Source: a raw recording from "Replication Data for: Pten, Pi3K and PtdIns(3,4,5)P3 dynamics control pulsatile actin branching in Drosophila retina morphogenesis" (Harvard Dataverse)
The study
The authors film living Drosophila retinas (pupal, inferred; exact age not recorded), comparing wild type with pten3, Pi3K21B and Rac1 Rac2 mutant eyes and other Rac1 and Pi3K manipulations, using reporters of junctions, F-actin, myosin II, PIP3 and related proteins. Pi3K makes PIP3; Pten removes it.

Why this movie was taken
It is one of several pten3 junction recordings, deposited alongside wild-type and Pi3K21B ones; it was not selected for any event. The eye is mutant for pten3 (EGUF method). Grey is alpha-Catenin::Venus, marking adherens junctions. Single panel, confocal, face-on. In general, each ommatidium has four cone cells inside two primary pigment cells, surrounded by lattice cells and bristles. 60 frames, 59.4 s apart, 0 to 58.4 min (acquisition frames 1-60); 0.106 µm per pixel. No stimulus is recorded. Frames are smoothed, z-projected, drift-corrected (black margins are padding) and processed with Stack Correction, which may alter brightness. The eye is curved and the slab thin, so dark edges, fading or changes in visible area may reflect focus drift or bleaching.

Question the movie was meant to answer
Without normal Pten, do cell contacts and cell shapes in the retina change over about an hour, and if so where and how?

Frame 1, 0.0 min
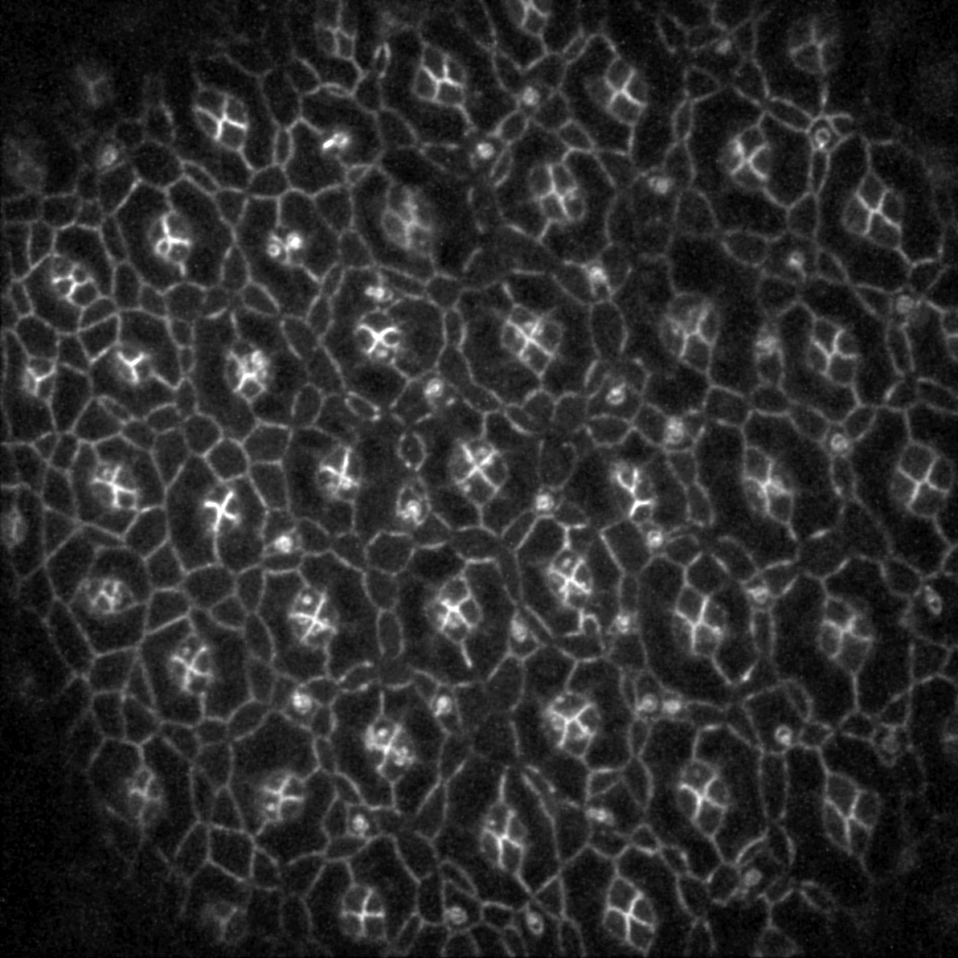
In this eye, α-Catenin::Venus outlines the adherens junctions that hold the epithelium together and couple each cell's actomyosin to its neighbours. Each ommatidium centres on four cone cells, enclosed by two primary pigment cells, and lattice cells and bristle groups fill the space between units. In other work on the fly retina, lattice-cell contacts shorten and lengthen repeatedly as contractile myosin and protrusive branched actin alternate, while the lattice narrows toward a single-file hexagonal mesh. Pi3K makes PIP3, which can promote Rac-driven actin assembly. Without normal Pten, PIP3 should be less well removed, so the test is whether contacts still keep their length and balance.

At the start, the tissue is continuous and its cell types are established. Cone–cone junctions carry the strongest α-Catenin, as expected of tightly adhering cone cells, and the primaries meet at seams above and below them. The lattice, however, is uneven: many polygonal cells sit two abreast, others are slender, and bristles are irregularly spaced. Several cone groups look distorted, some reduced to small bright rings. This could reflect Pten loss, incomplete patterning or the depth of the slice; one frame cannot separate these or show which contacts are moving.

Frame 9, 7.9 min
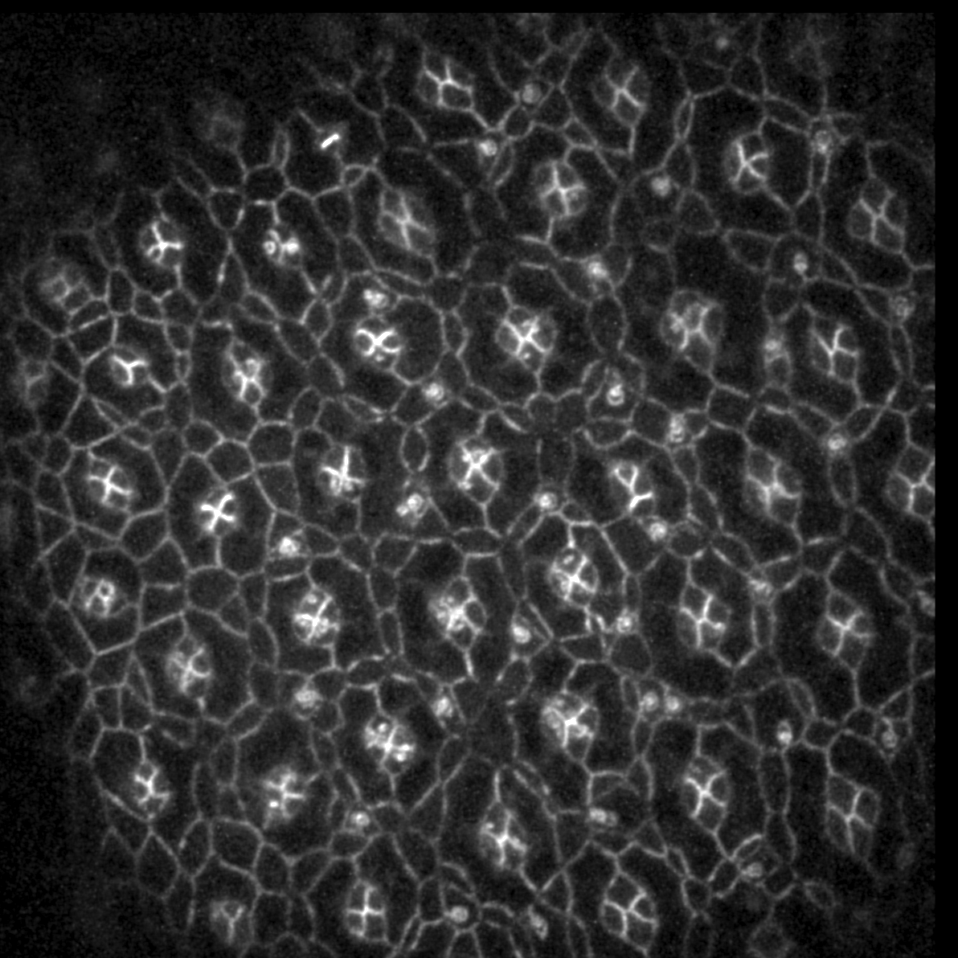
Over these eight minutes the epithelium mostly holds its architecture. Nearly all lattice cells I can follow keep their neighbours, the two-abreast stretches stay doubled, and I see no convincing neighbour exchange or cell loss. Individual lattice contacts bend, and a few change slightly in length. One example is a sharply stepped, α-Catenin-rich contact at the edge of a central ommatidium, which looks smoother by the end. Fluctuating actomyosin tension and protrusion could produce this, but these changes are too small to attribute to excess PIP3.

The fading at one edge affects cone and lattice junctions together while cone groups elsewhere sharpen, so it indicates focal drift rather than junction disassembly.

That also refines the earlier question about distorted cones. Some blurred groups resolve into ordinary four-cell clusters, so depth explained them. Others keep a clear three-armed junction throughout, which suggests genuinely abnormal cone contacts or number, probably established before filming.

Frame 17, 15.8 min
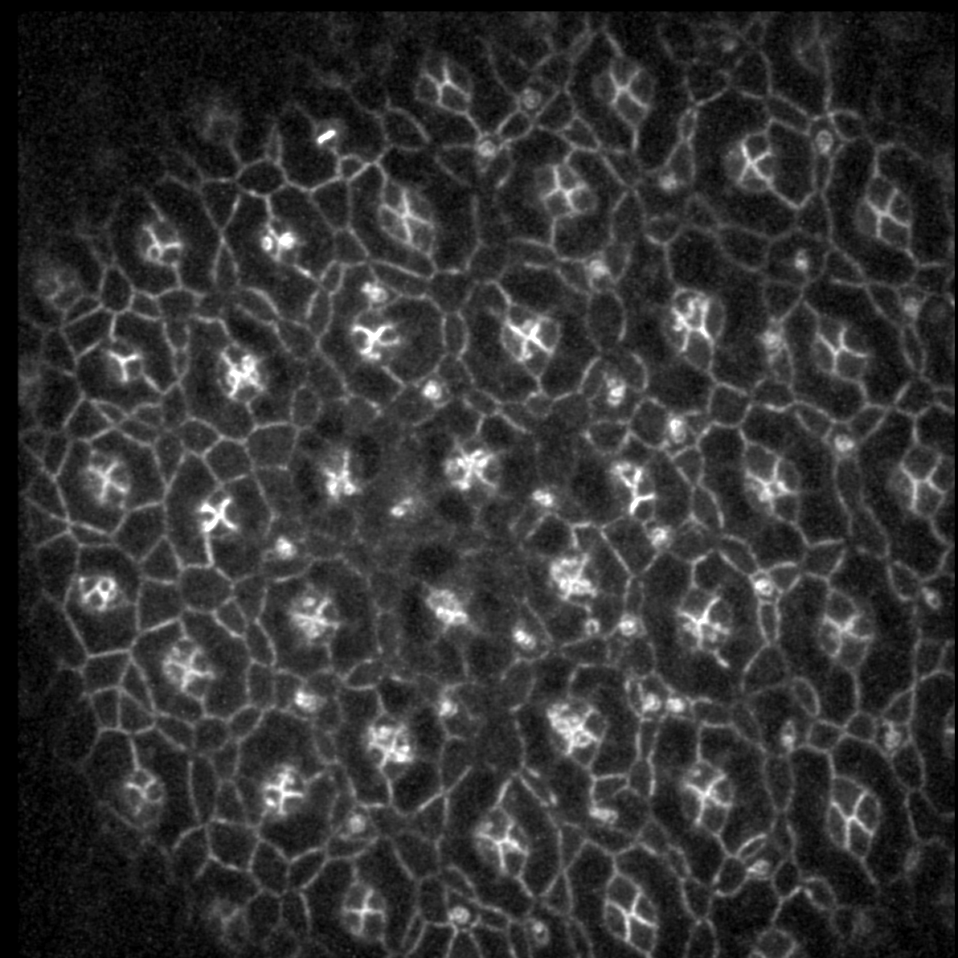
The lattice still looks settled, with its doubled rows in place, but one contact is now shrinking. Beside the ommatidium with a cross-shaped cone group, a slender lattice cell shares a short contact with a hexagonal cell of the doubled row. That contact keeps about 0.5–1 µm until 12.9 min and is close to a four-cell point, near 0.2 µm, by 15.8 min. No cell has yet gained a new neighbour there. Myosin pull along the contact is a likely cause, but it is unlabelled, and nothing here ties the change to excess PIP3.

Below the same cone group, the seam joining the two primaries gains α-Catenin and tilts slightly, from about 1.5 to 1.8 times the nearby lattice level, mostly after 11.9 min. Its actomyosin may be pulling harder and gathering adhesion complexes, though a shift in depth could contribute.

Lattice and primary junctions at the centre of the eye fade by 10.9 min, largely return a minute later, then fade again. Such rapid recovery across many cells fits the curved apical surface leaving the slab, not adhesion loss, so cone compaction there is also unreliable.

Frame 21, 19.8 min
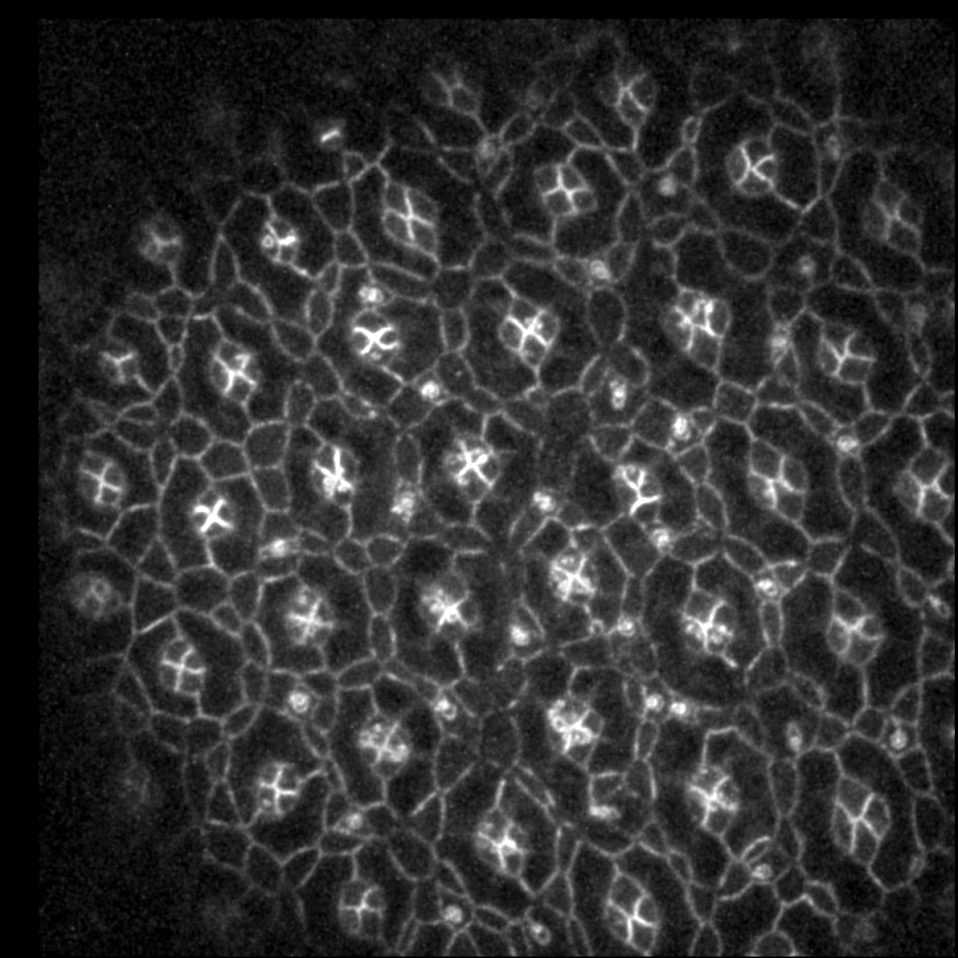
One neighbour pair in the lattice has now come apart: beside the cross-group ommatidium, the slender cell and the hexagonal cell lose their contact by 17.8–19.8 min, and they meet the adjoining lattice cell and primary at a single point. The slender cell's apex is also shrinking, from about 17 to 14 µm². Contraction of that cell could pull the contact shut, though force is not reported here. The other polygonal cells nearby keep their neighbours and roughly their size.

The primary–primary seam below the cross stays rich in α-Catenin, at about 1.8–1.9 times the lattice level through 19.8 min. Its brightest part moves outward, away from the cone cells, as its lower end tilts. Adhesion complexes are being redistributed along the seam rather than lost, perhaps under changing actomyosin tension.

The adherens junctions at the centre prove intact: primary and lattice outlines reappear within a minute, before 16.8 min, and stay. Rebuilding so many contacts that fast is implausible, so this supports focal drift, as does the simultaneous loss of whole ommatidia at the eye's edge.

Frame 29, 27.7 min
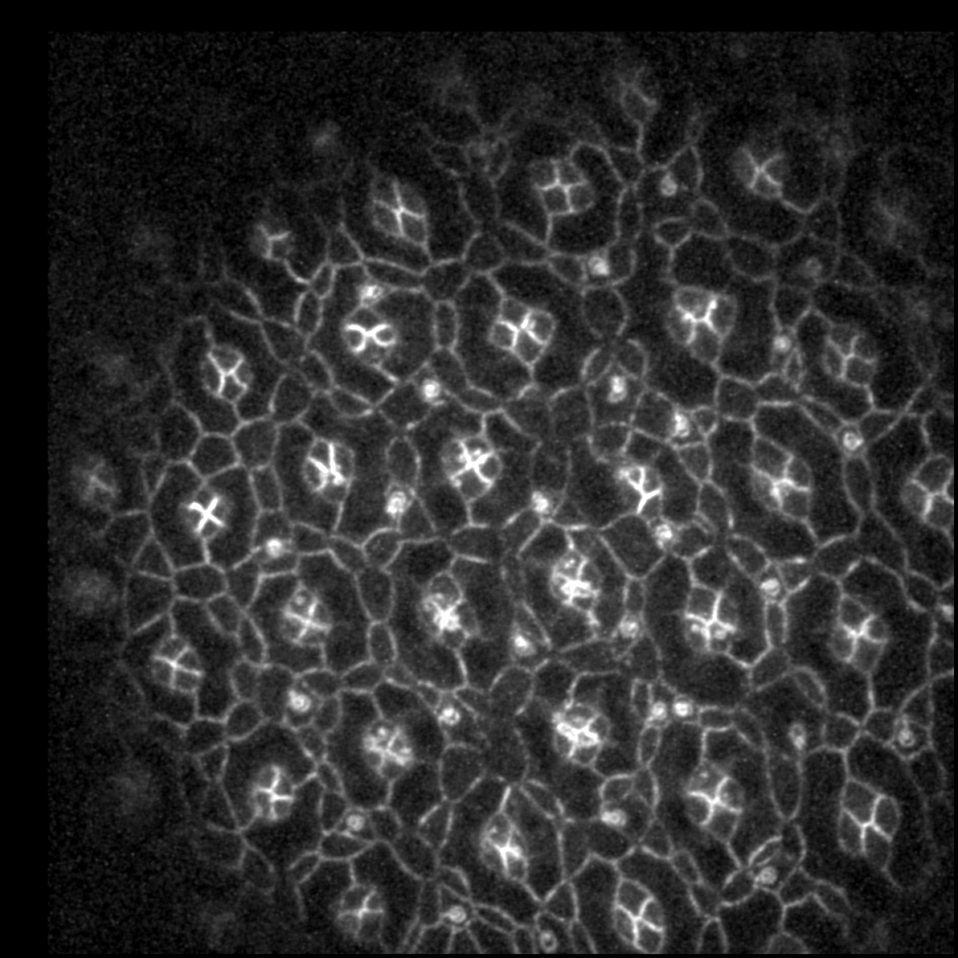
The lattice is exchanging neighbours at one site. Beside the cross-group ommatidium, where the slender and hexagonal cells separated, the polygonal lattice cell above reaches the ommatidium's primary cell by 21.8 min and holds a contact of about 1.8 µm at 27.7 min. Meanwhile the slender cell's apex tightens from about 14 to 11 µm². The exchange starts before the depth shift at 23.8 min and continues after it, so focus does not explain it. Shrinkage of one contact and growth of a new one fit alternating tension and protrusion, but neither is labelled.

On the other side of the seam, a lattice cell near a bristle loses its roughly 1 µm contact with the slender cell below it by 21.8–23.8 min, leaving a four-cell point.

Between 22.8 and 23.8 min, ommatidia near the eye's edge dim together while junctions closer to the centre sharpen, as expected if the slab moved toward the top of the dome. A small ring beside a peripheral cone group disappears at that step, so its loss is not evidence of junction removal. The cone group below a bristle resolves into loops on either side of a short central contact.

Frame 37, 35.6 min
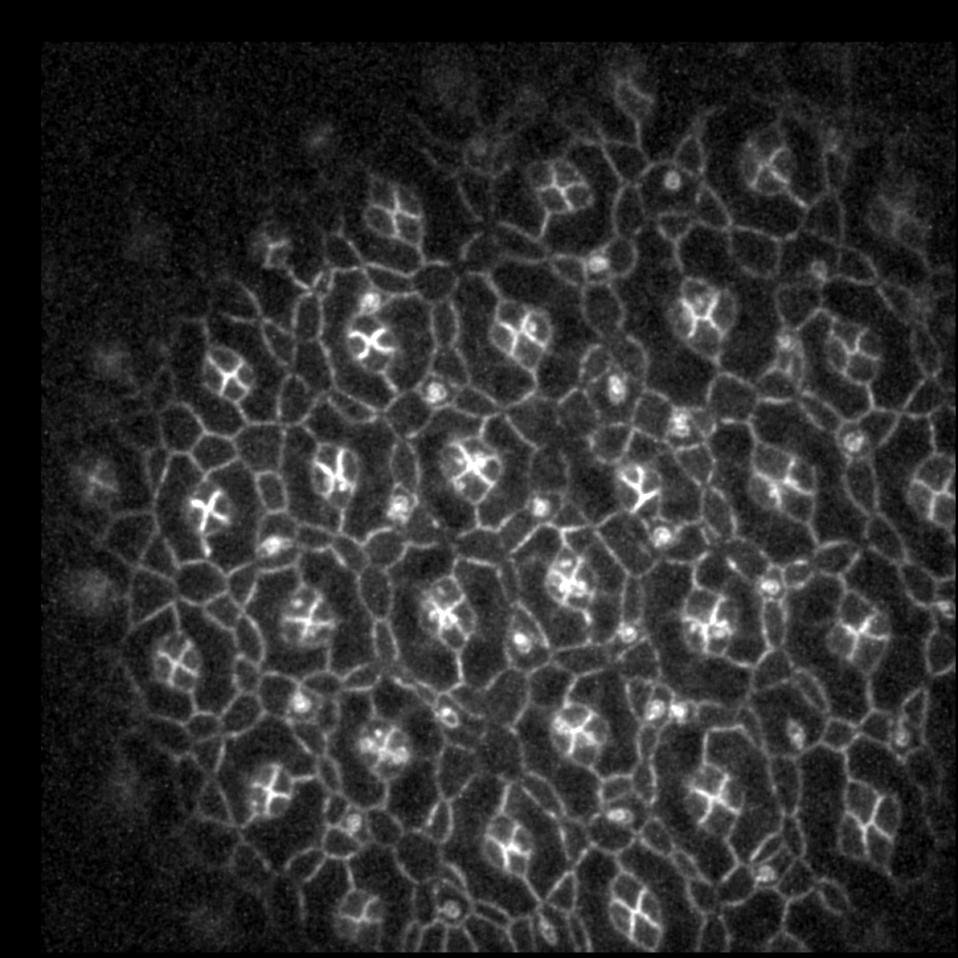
The neighbour exchange beside the cross-group ommatidium is now complete: the polygonal lattice cell and the primary widen their new contact from about 1.8 to 3 µm by 34.6–35.6 min, while the slender cell below is at its smallest, about 10 µm², and no longer touches the hexagonal cell. The slender apex has lost over 40% of its area since about 15 min. Contraction of that cell or protrusion from its neighbours could drive this; α-Catenin alone cannot tell them apart.

The two primaries beneath the cross also redistribute α-Catenin along their seam. The seam is still moderately bright at 27.7 min and weakest at 30.7 min. From 32.7 min a compact patch, about 0.6 µm long, forms partway along it, and by 35.6 min reaches about twice the lattice level while the outer part stays faint. Nearby lattice junctions do not brighten to match, so a general focus or brightness change is a poor explanation. A local tension pulse is possible, though myosin is unlabelled and Pten's role untested.

The cone group with two loops closes its short central contact to a compact X by 31.7–35.6 min; no new cone contact appears.

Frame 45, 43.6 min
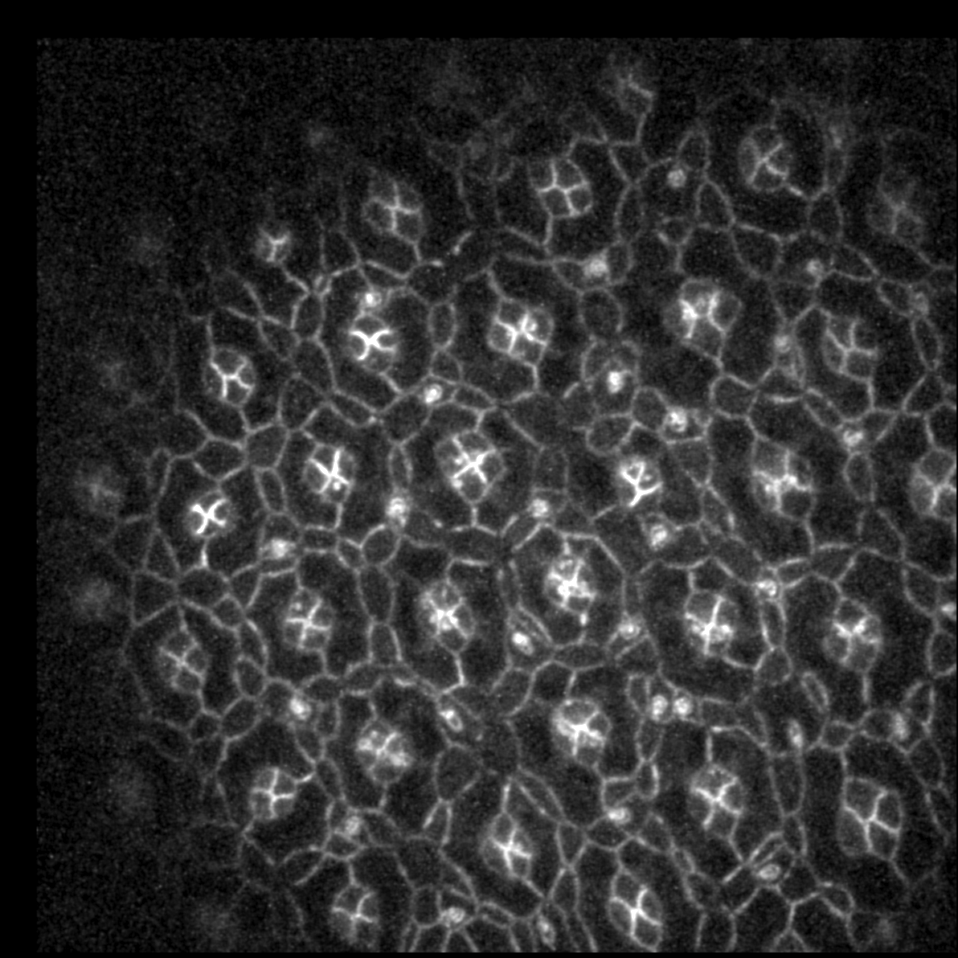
The primary cells under the cross-shaped cone group keep α-Catenin concentrated on their shared seam while moving it. The patch travels outward by about 1.2 µm between 34.6 and 41.6 min and lengthens, and at 43.6 min the seam still stands at twice the lattice level. So this is a sustained, shifting enrichment, unlike the earlier and weaker rise. It fits junction reinforcement under actomyosin tension, although only α-Catenin is reported.

The neighbour exchange nearby begins to reverse. The contact between the polygonal lattice cell and the primary shortens from about 3 to 1.5 µm by 43.6 min, while the slender cell stays small, near 10 µm², and has not yet regained its old neighbour. A contact that lengthens and then shortens again points to fluctuating forces rather than a one-way rearrangement.

Elsewhere, a slender lattice cell between two ommatidia opens into a clearer oval by about 39.6 min and keeps its neighbours. Its apex has probably relaxed modestly, though the plane could also cross it differently. The compact cone group remains X-shaped, with no new cone–cone contact.

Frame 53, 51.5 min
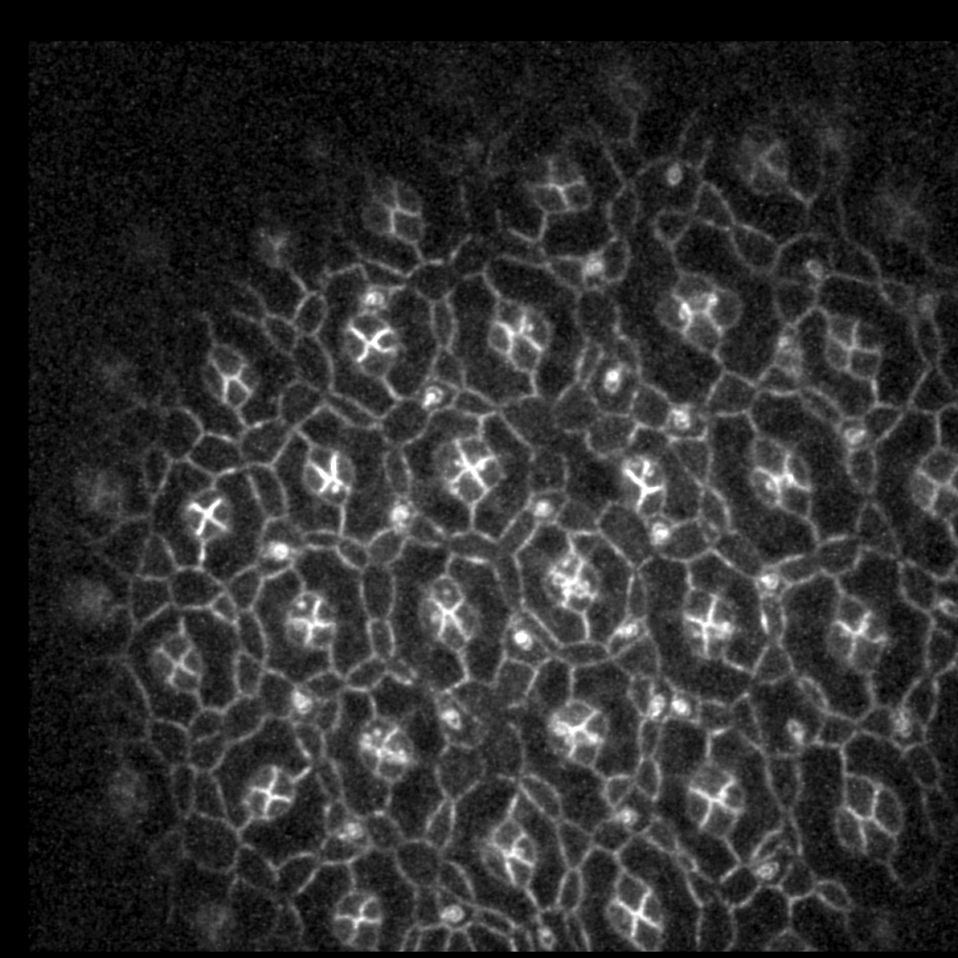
The earlier neighbour exchange undoes itself. Beside the cross-group ommatidium, the contact between polygonal lattice cell and primary closes by 49.5–51.5 min, bringing the slender and hexagonal cells back to a shared point. Over the same minutes the slender cell's apex expands from about 10 to 16 µm², so relaxation or protrusive growth of that cell probably helps it push back between its neighbours.

On the other side of the seam, the bristle-adjacent lattice cell regains contact with the slender cell below it by 47.5 min, more than 1 µm long. The small triangular cell beside them is squeezed from about 9 to 5 µm². One cell expands as another tightens, so contractile balance differs between near neighbours.

The seam under the cross stays enriched. In a lower ommatidium, the outer end of a primary–primary seam brightens by about a quarter at 50.5–51.5 min, a small change that could be noise or depth.

Ommatidia fade at one edge, including the three-armed cone group, as the slab moves across the dome. The compact cone group remains near an X, with at most a short central contact reappearing from 50.5 min.

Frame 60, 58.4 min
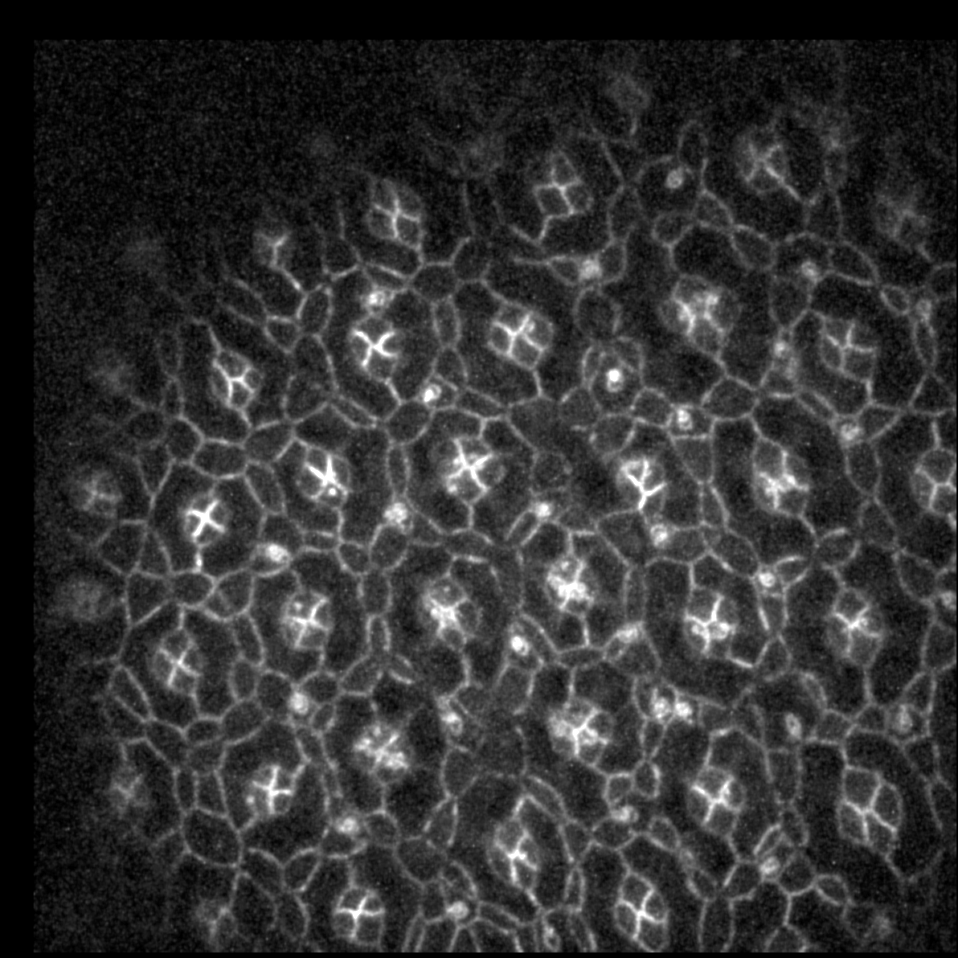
The original neighbours are back together. By 53.5 min the slender cell beside the cross-group ommatidium again shares about 1.3 µm of contact with the hexagonal cell, and keeps it to 58.4 min, so the exchange there was reversible within the hour. Opposing swings of contraction and protrusion are the likely cause, but neither is labelled.

Beside the bristle, the small triangular lattice cell stays compressed, at about 5–6 µm², and the border between it and its larger neighbour becomes faint after 54.5 min. The pair can look like one broad polygon, but a weak dividing line remains, so this is neither cell loss nor opening of the small cell. The polygonal cell beneath the primary seam also shrinks, from about 20 to 15 µm². The apices in this patch may be tightening together.

Under the cross, α-Catenin remains about twice the lattice level, in a compact patch on the outer half of the seam. Peripheral ommatidia regain outlines while some central cones blur, consistent with a deeper slab.

These pten3 cells therefore remodel contacts locally while the overall layout holds.

